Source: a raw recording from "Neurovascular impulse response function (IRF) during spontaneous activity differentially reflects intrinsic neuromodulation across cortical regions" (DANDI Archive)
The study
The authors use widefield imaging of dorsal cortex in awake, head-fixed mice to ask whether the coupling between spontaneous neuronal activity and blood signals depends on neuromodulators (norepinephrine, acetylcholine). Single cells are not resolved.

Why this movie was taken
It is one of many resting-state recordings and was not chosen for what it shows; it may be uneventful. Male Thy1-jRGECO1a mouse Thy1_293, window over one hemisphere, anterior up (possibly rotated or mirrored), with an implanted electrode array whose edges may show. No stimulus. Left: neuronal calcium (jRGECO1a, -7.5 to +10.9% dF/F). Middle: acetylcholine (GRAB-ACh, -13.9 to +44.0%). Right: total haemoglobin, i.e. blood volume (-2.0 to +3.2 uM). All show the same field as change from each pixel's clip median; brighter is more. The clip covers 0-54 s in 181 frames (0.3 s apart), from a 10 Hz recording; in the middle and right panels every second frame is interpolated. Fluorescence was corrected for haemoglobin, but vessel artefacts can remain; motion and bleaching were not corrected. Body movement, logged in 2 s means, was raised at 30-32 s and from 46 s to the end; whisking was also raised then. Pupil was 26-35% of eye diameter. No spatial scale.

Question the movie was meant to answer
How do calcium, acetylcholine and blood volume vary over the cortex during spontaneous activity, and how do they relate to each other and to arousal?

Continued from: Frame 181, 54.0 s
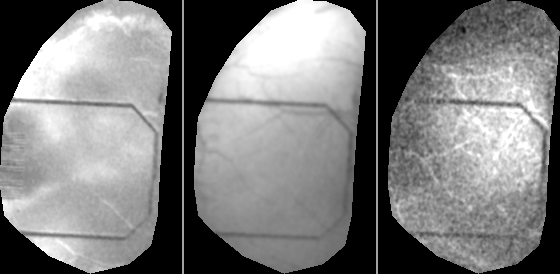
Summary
Pyramidal-cell activity, acetylcholine release and vessel tone interact in cortex, but here they run on different timescales. During quiet, up to about 24 s, regional calcium patches alternate within a second or less, with broad bursts at 5.7 and 8.1 s and widespread silences at 16.8 and 18.6 s, while acetylcholine sinks with small ripples of a few percent. Acetylcholine turns up around 24-28 s, before logged movement, slips back, then climbs through the 30-32 s movement, peaks at 33.0 s and falls, probably following basal forebrain release and clearance. The second movement period, from 46 s, brings about twice the acetylcholine rise, which lasts to the end. Both movement-related rises are about twice as large anteriorly as posteriorly.

In both movement periods, central-to-medial pyramidal cells burst repeatedly (31.2-32.7 s; from 46.2 s), and from 48.3 s medial calcium stays high between bursts. Blood fills medial tissue and vessels about a second after several bursts, fitting arteriolar dilation. At 54.0 s calcium surges anterolaterally while those vessels drain but stay relatively full. Faster, field-wide blood swings, roughly every 3-4 s, occur throughout. Sideways displacement does not explain them, since smooth tissue changes too and the array edges stand out mainly because they carry no blood; vessel tone or pressure may.

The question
The movie answers this partly. Calcium is regional and fast; acetylcholine is slow and shared across the field, with an anterior-weighted rise during movement; blood volume is mostly a field-wide signal (about 85% of its variance) with a smaller local part. Once the field-wide part is removed, the blood map resembles the calcium map of 0.9 s earlier, weakly in quiet (mean spatial correlation 0.39) and strongly in the two movement periods (0.64 and 0.87, although the late pattern is so steady that the lag is poorly defined). Acetylcholine tracks arousal best, but its upturn by 27.9 s precedes logged movement. Broad quiet bursts at 5.7 and 8.1 s coincide with acetylcholine rises of only 3-5%; crosstalk between the sensors is too small for this (PMC11177117), though residual haemoglobin may contribute at 8.1 s. One clip with two movement periods, possible residual haemoglobin absorption and coarse movement logging cannot show that acetylcholine controls coupling.

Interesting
First, anterior acetylcholine lags by about 3 s in the upturn at 24-27 s, yet rises most in both movement periods (about 22% against 12% by 33.0 s; 32-34% against 15% by 49.5 s). The quiet decline is nearly even, so a simple difference in sensor expression explains this poorly, although anterior values at the display floor and ceiling are clipped. Different basal forebrain groups may serve anterior cortex, or clearance may differ; dark vessels at 54.0 s suggest some absorption. Imaging cholinergic axons alongside a non-binding mutant sensor would test this.

Second, medial calcium pulses recur every 0.6-1.5 s in the second movement period (46.5, 47.4, 48.6, 49.2, 50.4, 51.3-51.6, 52.2 and 52.8 s), on a raised level and sometimes with an anterolateral focus. They could follow repeated limb movements or recurrent excitation and inhibition, and frames 0.3 s apart could alias a faster rhythm. I am fairly sure activity fluctuates on a raised level, but not why. High-speed limb video and local silencing would separate these.

Third, local coupling is present in quiet but clearer during movement. The lateral silence at 16.8 s is mirrored in the blood map about a second later, while the compact 25.2 s rebound leaves only a weak match. Coupling may depend on state, or medial bursts may simply be stronger and better summed against the same field-wide swings. My confidence is low. Matched optogenetic bursts in both states, with cholinergic blockade and motion correction, would test it.

